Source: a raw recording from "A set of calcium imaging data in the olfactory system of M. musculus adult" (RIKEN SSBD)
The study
In vivo two-photon GCaMP imaging of the adult mouse olfactory system, from sensory neurons to mitral/tufted (M/T) cells, comparing activity during nasal airflow (natural breathing, artificial sniffing or continuous flow) and during odors at several dilutions.

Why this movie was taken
It is one of a series of short scans of the dorsal olfactory bulb in an anesthetized mouse, recording ongoing activity of M/T cell dendrites in glomeruli with GCaMP3 (brighter when calcium rises). No odor is listed; the airflow condition and sniff times are unknown. Both panels show the same 509 x 56 µm strip (0.66 µm per pixel, enlarged 3x). Top: gray fluorescence, lightly smoothed. Bottom: dF/F against the mean of the whole movie, so there is no separate pre-stimulus baseline; black no change, red +12%, yellow +32%, white +60% or more, blue -10%, cyan -20%. It is blurred (5 µm), with detector offset not subtracted. 120 frames, 0.061 s apart, 0.0 to 7.3 s. Motion and bleaching are uncorrected. No glomerulus is labelled. The recording was not chosen for its content and may be uneventful.

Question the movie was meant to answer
Without a listed odor, does M/T dendrite fluorescence change over time, and if so where, when and with what regularity?

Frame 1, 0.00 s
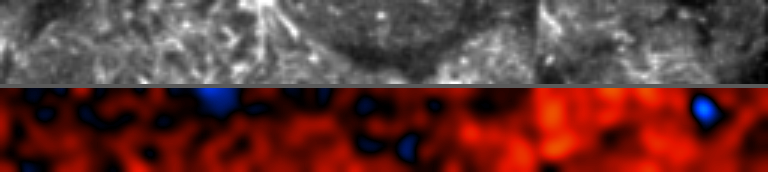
Mitral and tufted cells, the output neurons of the olfactory bulb, are being filmed where their apical dendrites branch into glomeruli. In the mouse, each glomerulus collects axons from sensory neurons expressing one odorant receptor. Those axons release glutamate onto the tufts, and local juxtaglomerular interneurons shape the response. Dendritic depolarization and spiking let calcium in, and GCaMP3 brightens. Many sensory neurons also respond to the mechanical force of airflow, so sniffing alone can drive glomeruli rhythmically. With no odor listed, the recording asks whether the tufts fluctuate anyway, and whether they do so in a regular rhythm.

Here the labelled dendrites form patches of fine, textured neuropil, probably glomerular tufts, with thicker bright processes converging at one patch edge. The darker bands between them probably hold unlabelled interneuron bodies or vessels. The tufts are already unequal: neuropil in the last third averages about 10% above its movie average, and the tuft beside the round patch about 8%, while most of the rest is only 2-3% raised. Calcium may therefore be high in one glomerular group, perhaps after a recent sniff-driven input. However, the reference is the whole-movie mean, and two other scans of this series also open a few percent high, so part of this may be a start-of-scan effect; a subsequent fall and recovery would favour activity.

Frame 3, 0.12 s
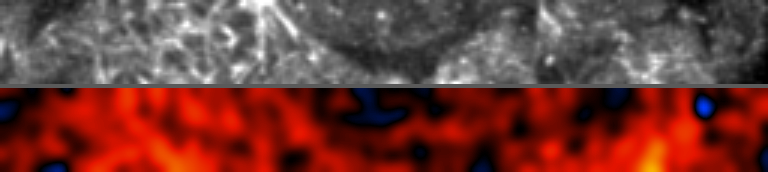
Dendrites in separate parts of the strip are now moving apart, which argues against bleaching as the main cause, since bleaching would dim them all. The neuropil left of the converging processes rises from about 2% to about 10% above its movie average within one 0.06 s frame, and largely holds at 0.12 s. A jump that lasts fits a synchronous calcium influx, probably from shared sensory-neuron glutamate input and dendritic spiking, with GCaMP3 clearing afterwards. The round, dim patch in the middle gains only a few percent, so the rise is mainly regional.

The last third, treated earlier as one raised group, splits: its near part falls from about 13% to 3% between 0.06 and 0.12 s, while the tuft farther along climbs to about 14%, with one spot near 28%. So steep a fall is demanding for GCaMP3, whose calcium release in vitro at body temperature has a half-time near 0.13 s [PMC4630588]; it would need a level well above rest beforehand. Fine processes on the left sharpen briefly at 0.06 s, so a small focus shift may contribute there. Two changed frames cannot yet show a sniff rhythm.

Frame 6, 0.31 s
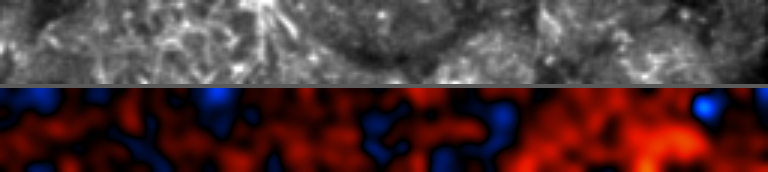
Dendrites in the two regions are now on different time courses. The neuropil left of the converging processes stays about 9% above its movie average through 0.18 s, then falls to about 3% by 0.25 s and to average at 0.31 s. The far tuft holds on at about 14% through 0.18 s and is still near 10% at 0.25 and 0.31 s. That persistence fits continuing input, or calcium cleared slowly while GCaMP3 releases it.

The left fall, largely done in about 0.1 s, is steep. GCaMP3 itself can lose about half of its elevation in 0.13 s [PMC4630588], so such a fall is possible if calcium leaves the dendrites quickly, but a brief shift in focus could also add to it. The near part of the last third, slightly below average at 0.25 s, is back about 5% above it one frame later while the left neuropil is still falling, so the two groups of dendrites do not share one time course. A breathing cycle under anesthesia typically lasts 0.25-0.5 s [PMC7378796], so rhythm remains untested.

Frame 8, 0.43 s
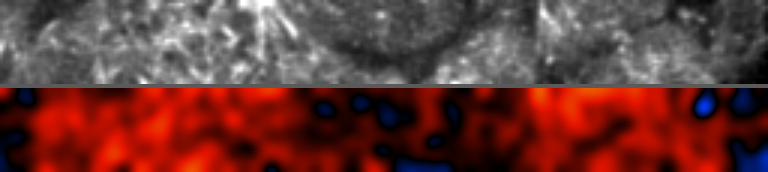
Dendrites left of the converging processes brighten a second time, climbing from their movie average at 0.31 s to about 5% above it at 0.37 s and 8% at 0.43 s. This stepwise build-up fits calcium entering many tufts together, probably through renewed sensory-neuron glutamate release. The round middle patch stays near average, so a general change in illumination is unlikely.

The near part of the last third rises sooner, from about 5% at 0.31 s to 13% at 0.37 s, then eases to 10%. The far tuft joins that step briefly, from about 10% to 12%, before dropping to 7% at 0.43 s. The near part therefore peaks about one frame before the left neuropil, as would happen if different glomeruli were driven at different phases of one breath.

The near part's peaks are about 0.31 s apart and the left neuropil's about 0.37 s, a plausible breathing interval. Breathing could also move the tissue through focus in the same rhythm, and two rises do not establish regularity.

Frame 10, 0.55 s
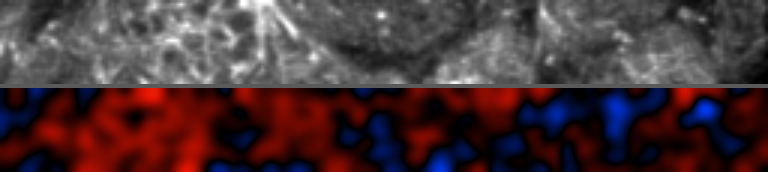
Dendrites left of the converging processes are now coming down from their second rise, and more gradually than from the first: this neuropil is still about 7% above the movie average at 0.49 s, easing to roughly 4% at 0.55 s. A build-up followed by a graded fall fits a brief calcium influx that is then cleared while GCaMP3 releases it.

The last third comes down faster. Its near part drops from about 10% to around average within one frame, then slightly below, and the far tuft goes from about 7% to 1% in the same step. The two tufts had climbed together at 0.37 s, so a shared end of input is possible. The fall is steep for GCaMP3, however, and the round middle patch dips slightly in the same frame, so a small focus or brightness change may add to it. The near part began falling a frame earlier than the left neuropil, as it began rising a frame earlier, which keeps separately timed input open.

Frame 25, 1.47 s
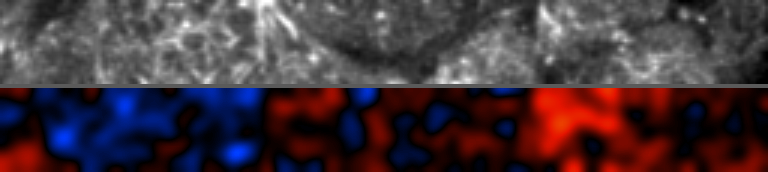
Dendrites in the near part of the last third now pulse regularly: they peak about 8-9% above the movie average at 0.74, 1.11 and 1.47 s, with lows of about 4-5% below at 0.61, 0.92 and 1.29 s. The 0.37 s spacing is plausible for breathing under anesthesia, when mice breathe at 2-4 Hz [PMC7378796]. The whole patch brightens and dims together up to sharp borders, and structures move sideways by less than about half a micrometre. That favours sniff-driven glutamate release and calcium entry into one glomerulus, although axial movement was not recorded.

The left neuropil follows the same beat about one frame later, peaking at 0.80 and 1.17 s, but on a sinking level: its peaks shrink from about 5% to 3% and its lows deepen to about 6% below at 1.41 s. Calcium there probably keeps a breathing ripple while tonic activity declines. It can be low while the near part is high, so uniform brightness change cannot explain both. The tuft beyond the round patch peaks at about 7% at 1.17 s.

A small bright structure beyond the far tuft rises to about 10-15% from 0.7 to 1.2 s, across more than one breath, so it may be a cell or process with slower activity.

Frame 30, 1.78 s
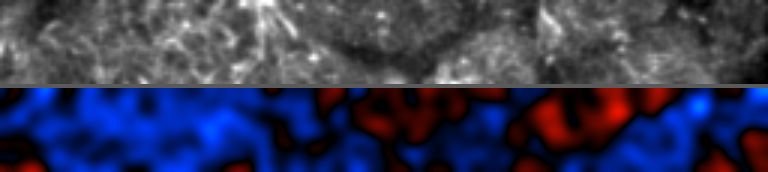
Dendrites in the near part of the last third complete another cycle. They ease from about 9% above the movie average at 1.47 s to 5% at 1.54 s, sink to about 4% below by 1.66 s, and climb back over two frames to about 3% above at 1.78 s. The spacing extends the earlier series and fits breathing-linked input. A swing of about 13% down in 0.2 s is within what GCaMP3 release allows if the dendrites also carry raised calcium between breaths, so it does not require movement.

The far tuft peaks later, at about 6% at 1.54 s, then fades stepwise to about 5% below by 1.78 s and does not join the neighbouring rebound. A graded fall over a quarter of a second looks like calcium clearance.

Neuropil left of the converging processes is also at a small peak, near average, at about 1.54-1.60 s, then settles to about 5% below by 1.72 s and stays there, while the round patch remains about average. Because the reference is the whole-movie mean, this low state probably means quiet tufts between inputs, and need not indicate inhibition.

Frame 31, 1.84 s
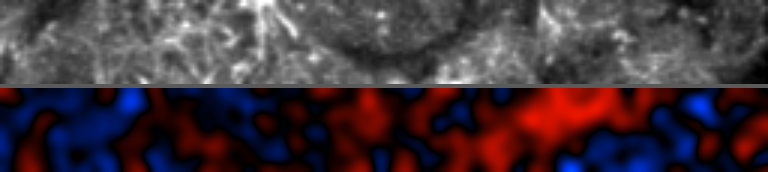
Dendrites left of the converging processes leave their low state in one 0.06 s step, going from about 5% below the movie average to a patchwork around it. Synchronous calcium entry after renewed sensory-neuron glutamate release could begin this way. Fine processes do not sharpen as the region brightens, so a move into better focus is not evident. Since the neuropil has only returned to average, this is a small step on the breathing beat, not yet a strong input.

Dendrites in the near part of the last third climb from about 3% to 8%, their next peak 0.37 s after 1.47 s, and the elevation now extends into the tuft beside the round patch, which goes from slightly low to about 4% above. The far tuft remains about 2% below average, so illumination alone cannot explain the change. The joint rise of the two neighbours fits glomeruli driven by the same breath with nearly the same timing.

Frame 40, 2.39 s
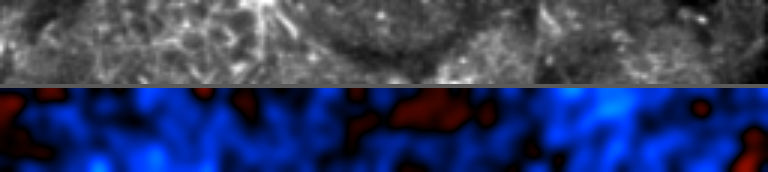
Dendrites in the near part of the last third go through another full cycle: from about 8% above the movie average at 1.84 s they sink to about 5% below at 2.03 s, climb in steps to about 5% above at 2.21 s, then drop to about 9% below by 2.39 s. The 0.37 s between peaks extends the series with no missed beat. Rise and fall each take about three frames, and the patch changes as one unit, which fits a breath-driven calcium signal; axial movement in time with breathing cannot be excluded.

Left of the converging processes, the neuropil keeps the same beat on a lower level and about one frame later: near average at 1.90-1.96 s, about 4% below at 2.09 s, near average at 2.27 s and about 5% below again at 2.39 s. The input raised as possible at 1.84 s was therefore one small breathing ripple and did not grow further. The far tuft drifts down to about 7% below. These regions are now low together while the round patch stays about average, which fits quiet tufts between breaths.

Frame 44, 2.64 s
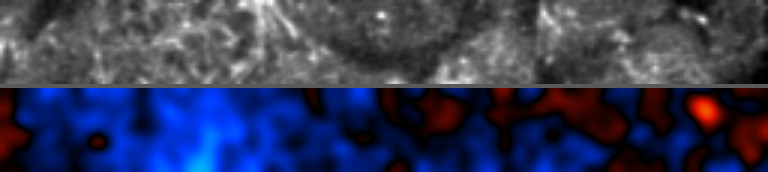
Dendrites in the near part of the last third start another cycle on schedule, going from about 9% below the movie average at 2.39 s to about 5% above at 2.52 s, staying near 4% at 2.58 s and back to average by 2.64 s. That is about 0.31 s after the 2.21 s peak, one frame short of the usual interval. The tuft beside the round patch joins weakly, while the far tuft stays about 5% low until it nears average at 2.64 s.

Neuropil left of the converging processes sits about 5% below average, barely lifts at 2.58 s, and sinks to about 7% below. Its breathing ripple almost vanishes here while its neighbour across the round patch keeps pulsing, so sniff-driven input can apparently weaken in one glomerular region and persist in another.

One small bright structure beyond the far tuft instead climbs over several frames, to about 16%. It rose similarly at 0.7-1.2 s, so calcium may build up slowly in a single process or cell body, though its dark surround makes it sensitive to small shifts.

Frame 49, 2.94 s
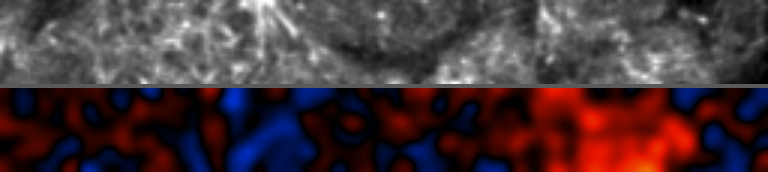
Dendrites across the near part of the last third and the far tuft now brighten together, the broadest rise there since the opening frames. The near part, about 5-6% below the movie average at 2.70-2.76 s, is near average at 2.82 s and about 6% above at 2.89 and 2.94 s. The far tuft follows a frame later, from about 3% to 9%. This stepwise recruitment fits sensory-neuron glutamate release driving calcium into several tufts at slightly different phases of one breath, and the interval since the last peak, about 0.37 s, continues the series.

Neuropil left of the converging processes reaches its lowest state so far, about 10% below average at 2.82 s, then recovers to average within two frames. Its slow decline since the start thus ends abruptly, on the breathing beat. Fine processes there do not sharpen during the recovery, and a recovery from the deepest low rules out bleaching as its main cause, so a return of input is the simpler reading.

The small bright structure beyond the far tuft fades from about 16% to 5% over several frames, consistent with either calcium clearance or drift.

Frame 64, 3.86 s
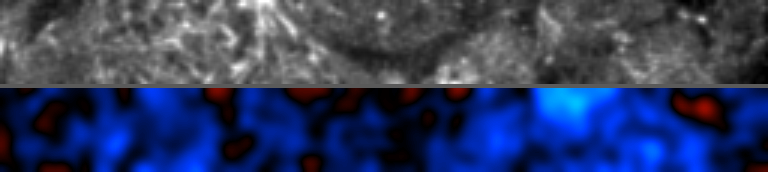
Dendrites in the near part of the last third keep the beat for two more breaths: from about 6% above the movie average at 2.94 s they fall to 4% below at 3.07 s, peak at about 5% at 3.25 s, fall to 8% below at 3.50 s and peak again, at about 4%, at 3.62 s. A fall of that size over two frames is steep but possible for GCaMP3 if calcium stays above rest between breaths.

The far tuft holds about 9% through 3.07 s, clears by 3.25 s, and rises again to about 8% at 3.38-3.44 s. Its peaks here come one to three frames after its neighbour's, so the two can look opposite within a breath. Glomeruli driven at different phases of one breath would give this, as tufted and mitral cells do under anesthesia without odor [PMC7378796]; tilting tissue could mimic it. The left neuropil also peaks, about 3% above at 3.32-3.38 s.

By 3.86 s the near part sits about 10% below average, its lowest so far, with the far tuft at 8% and the left neuropil at 4% below. Quiet tufts between inputs explain this best; the small structure beyond the far tuft, still about 7% raised, argues against uniform dimming.

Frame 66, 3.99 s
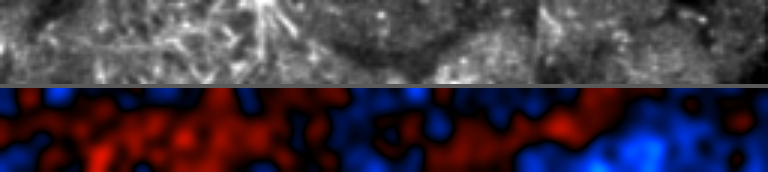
Dendrites left of the converging processes brighten together, from about 3% below the movie average at 3.93 s to about 3% above it one frame later. The rise comes 0.31 s after their small, patchy peak at 3.68 s, so it falls on the breathing beat. A broad step like this could be a synchronous calcium influx after sensory-neuron glutamate release; a further climb or slow decay would favour activity over a brief move into focus.

The near part of the last third starts earlier, recovering from about 10% below average to 2% below by 3.93 s and 2% above by 3.99 s. The tuft beside the round patch joins weakly, while the far tuft stays about 8% low, so illumination alone cannot explain the rise. This recovery makes bleaching an unlikely main cause of the 3.86 s low. The small structure beyond the far tuft loses its last few percent within one frame, ending an elevation that had lasted more than a second.

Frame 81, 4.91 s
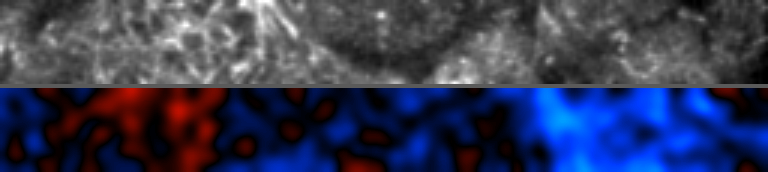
Dendrites left of the converging processes climb further, to about 8% above the movie average at 4.05 s, their strongest rise since the opening half second. They then come down in steps, to about 5%, 3%, 1% below and finally 5% below at 4.30 s. A two-frame climb and a graded fall over about 0.25 s fit a calcium influx followed by clearance, and the tuft beside the round patch rises with them. Smaller rises follow at 4.42-4.48 s, near 1%, and at 4.79-4.85 s, near 4%, with lows between, so these dendrites keep the 0.3-0.4 s series.

The near part of the last third pulses more deeply, low at 4.18, 4.54 and 4.91 s by about 9% and up to about 2% at 4.36-4.42 s and 5% at 4.73 s, again ahead of the left neuropil. The far tuft is about 5% raised from 4.36 to 4.48 s and then sinks steadily to about 8% below.

By 4.91 s dendrites across most of the last third are about 8-9% low while part of the left neuropil stays slightly raised. Uniform bleaching cannot explain that; glomeruli at different phases of the breath could, as could local tilt out of focus.

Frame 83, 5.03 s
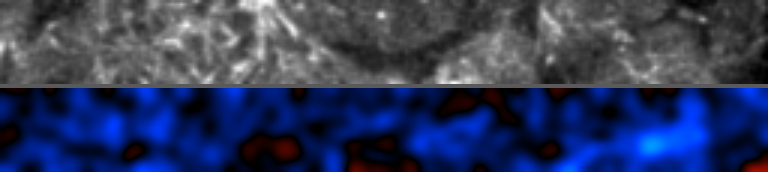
Dendrites left of the converging processes finish the fall that began after 4.85 s: from about 1% above the movie average at 4.91 s, with patches higher, they reach about 2% below at 4.97 s and 4% below by 5.03 s. Counted from the 4% level at 4.85 s, this is a decline over about 0.2 s, a pace that calcium clearance and GCaMP3 release can produce. It is the low phase of the same breathing beat.

The near part of the last third is a step ahead: it reaches its deepest low so far, about 11% below, at 4.97 s and is back to 2% below one frame later. The far tuft stays low throughout, at about 8-10%. The recovery only returns toward average, so it marks at most the start of the next input.

Most of the strip, including the round patch at about 3% below, is now mildly low. Quiet tufts between inputs could explain the glomerular part; the small dip in the otherwise steady round patch allows a minor shared brightness or focus change as well.

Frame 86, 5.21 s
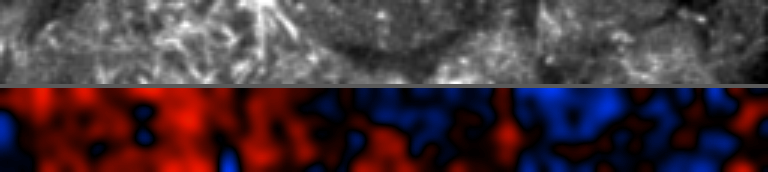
Dendrites left of the converging processes build up together over two frames: from about 4% below the movie average at 5.03 s, they turn patchy near 1% at 5.09 s, then reach about 7% above at 5.15 s, more in places, and ease to about 4% by 5.21 s. This graded, regional rise, about 0.37 s after the 4.79 s one, fits sniff-driven glutamate release and calcium influx. Fine processes there also look slightly crisper from 5.09 s, as brightening dendrites would against dim cell bodies, although a small focus change could do the same.

The near part of the last third rises first, reaching about 4% at 5.09 s, holds near 3% at 5.15 s and falls to about 3% below by 5.21 s while the left neuropil is still raised. It leads by about one frame, as in most earlier breaths. The tuft beside the round patch rises briefly at 5.15 s, while the far tuft only recovers to around average. The rapid recovery makes bleaching an unlikely cause of the widespread 5.03 s dip.

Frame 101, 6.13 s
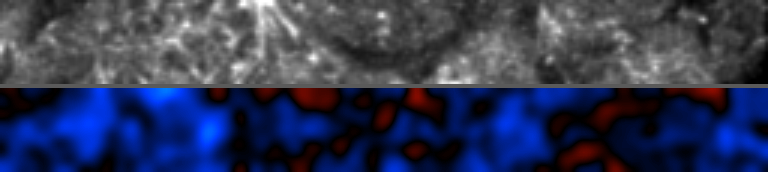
Dendrites left of the converging processes bring the 5.15 s rise down in steps, from about 7% above the movie average through 4% and 2% to about 3% below by 5.40 s. That quarter-second decline is one calcium clearance and GCaMP3 release could produce. They rise twice more, to about 4% at 5.53-5.59 s and 3% at 5.89-5.96 s, each followed by a similarly graded fall, so the 0.3-0.4 s beat continues.

The near part of the last third peaks ahead of each of these, at 5.46 and 5.83 s, with lows of about 6-8% at 5.34, 5.65 and 6.08 s. The far tuft peaks about two frames after its neighbour, near 3% at 5.59 s and 7% at 5.96 s. The two therefore look opposite in single frames, but the order repeats: near part first, far tuft later. Different input phases in neighbouring glomeruli would give this; tilting tissue remains an alternative.

By 6.13 s the left neuropil is about 5% low and much of the strip mildly low, as at 5.03 s. Quiet tufts between breaths explain this most simply, because earlier lows at this phase recovered.

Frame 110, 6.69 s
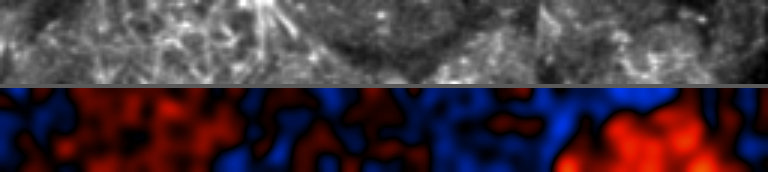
Dendrites in the far tuft now build activity across two breaths, one of their clearest events since the opening frames. This tuft is about 4% above its movie average at 6.26 s, reaches 8% by 6.39 s, eases only to 4% at 6.51 s, and climbs to about 14% at 6.63 s before easing to 11%. The elevation follows the tuft's rounded outline and outlasts the near part's swing to about 6% low at 6.39 s. Calcium entering one glomerulus's dendrites over successive sensory inputs could build up this way, if it does not clear fully between them. A focus change remains possible, since the tuft also looks crisper in raw fluorescence.

Left of the converging processes, dendrites rise to about 2% at 6.26 s and 5% at 6.63 s, about 0.37 s apart, with a low of about 3% below at 6.51 s. That keeps the breathing-like rhythm, again about a frame behind the near part's peaks at 6.20 and 6.57 s. The strip-wide rebound at 6.26 s makes bleaching an unlikely cause of the 6.13 s dip.

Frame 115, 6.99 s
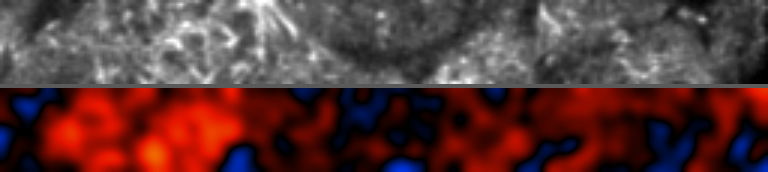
Dendrites left of the converging processes brighten together slightly more strongly than at 4.05 s, and so more than at any time since the opening half second. From about 2% below the movie average at 6.87 s they reach about 3% above at 6.93 s and 9% at 6.99 s, more in places, about 0.37 s after their last rise. This two-frame build-up across the neuropil fits sniff-driven glutamate release and calcium influx, while the round patch stays at average.

The near part of the last third recovers first, from about 9% low at 6.75 s to 3% above by 6.87 s and 6% at 6.93 s. Its lead of about one frame over the left neuropil, repeated in nearly every breath, could mean staggered inputs or tissue tilting.

The far tuft loses most of its elevation in one step, from about 11% to 3% by 6.75 s, then eases slowly to about 2% below by 6.87 s. That first step is steep for GCaMP3, so a focus change may add to it, but the two-breath build-up before it still looks more like activity than like the neighbour's single pulses.

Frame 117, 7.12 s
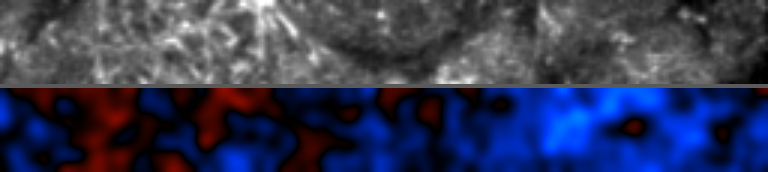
Dendrites left of the converging processes lose the 6.99 s brightening in two frames: from about 9% above the movie average they drop to about 4% one frame later and to average by 7.12 s. GCaMP3 releases calcium with a half-time near 0.13 s in vitro at body temperature [PMC4630588], so this fall would need dendrites starting about 20% above their resting level and calcium leaving quickly. That is possible, because the movie average is not a resting level, but it is near the limit, and a small focus change could add to it. The fall alone therefore decides neither for nor against sniff-driven calcium.

The near part of the last third falls first, from about 4% above to 3% low at 7.05 s while the left neuropil is still raised, then to about 9% low. It led the preceding rise too, so its lead covers the whole cycle, as expected for glomeruli driven at different phases of one breath, or for tilting tissue. The far tuft also sinks about 6% low, while the round patch barely changes. Earlier widespread lows recovered quickly, so this one need not be bleaching.

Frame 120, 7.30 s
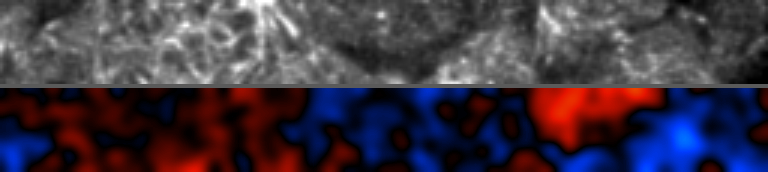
Dendrites in the near part of the last third swing from about 6% below the movie average at 7.18 s to about 4% above one frame later, and reach about 8% by 7.30 s. The left neuropil, about 2% low through 7.24 s, follows at 7.30 s, rising to about 2% above. The same region leads again. The far tuft stays about 7% low, so illumination alone cannot explain the rise.

The recording ends before this rise can decay. Overall, tuft fluorescence does fluctuate without a listed odor. The near part pulsed about every 0.36 s, 2.7 times per second, with some 20 peaks and no missed beat, and the left neuropil followed about 0.07 s later with uneven strength. That rate is plausible for breathing under anesthesia [PMC7378796]. Bright and dim dendrites of the near part rise by nearly the same fraction, the pulsing stops at the patch border, sideways movement stays below half a micrometre and the round patch hardly pulses. This pattern favours sniff-driven calcium in particular glomeruli over tissue movement. Without a breathing trace or a motion reference in depth, neither is proven.

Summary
Sensory-neuron axons release glutamate onto mitral/tufted dendrites in glomeruli, where depolarization admits calcium and GCaMP3 brightens. Because many sensory neurons also sense airflow, sniffing alone can drive this pathway. Here, dendrites in the last third started about 10% above the movie average, and the strip as a whole opened a few percent high, partly perhaps a start-of-scan effect. The near part of the last third then pulsed throughout, typically by about 10-20% from low to high. Neuropil left of the converging processes kept the same beat about one frame later, on a slow decline to about 10% below average at 2.82 s, then with stronger rises at 4.05, 5.15 and 6.99 s (7-9%). The far tuft varied more slowly, sometimes building over two breaths (8% at 6.39 s, 14% at 6.63 s). The round middle patch changed least. In the near part, bright and dim dendrites rose by nearly the same fraction up to the patch border, with almost no sideways movement, which favours sniff-driven calcium; depth movement remains possible.

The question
Largely answered for where, when and how regularly. Fluorescence changes without a listed odor, most regularly in the near part of the last third: about 20 peaks, 0.31-0.43 s apart, mean 0.36 s or 2.7 per second, with none missed. The left neuropil follows about 0.07 s later with variable strength, and the tuft beside the round patch follows within a frame. Two other scans of the series pulse at nearly the same rate in some patches only. Mice under anesthesia breathe at 2-4 Hz, and glomerular inputs and tufted cells lock to it at baseline [PMC7378796]. Different states in different regions rule out uniform illumination change or bleaching as the sole cause. Fast falls do not exclude calcium, because GCaMP3's release half-time is near 0.13 s in vitro at body temperature [PMC4630588] and the movie average is not a resting level. The cause is not proven, because breathing and depth movement were not recorded.

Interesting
1. Dendrites in the near part of the last third peak about one frame before the left neuropil in nearly every breath. This could mean glomeruli receive airflow input at different phases, or tissue tilts with each breath. The lead is fairly sure, its cause uncertain. Test: fast imaging with a breathing trace and a calcium-insensitive red marker.

2. The far tuft carries only a weak breathing pulse, about 0.08 s after its neighbour, on slower swings that can build across two breaths (6.3-6.7 s). It looks opposite to its neighbour in some frames, but there is no steady alternation. It may sum successive inputs more than its neighbour does. Confidence is low. Test: occlude the nostril or block glutamate receptors, with motion-corrected volumetric imaging.

3. The round middle patch hardly pulses, less than 1%, although pulsing tufts lie nearby. It may be a glomerulus whose sensory neurons respond weakly to airflow. The steadiness is sure, the reason a guess. Test: controlled nasal airflow and deliberate small focus steps, then odors to map its tuning.

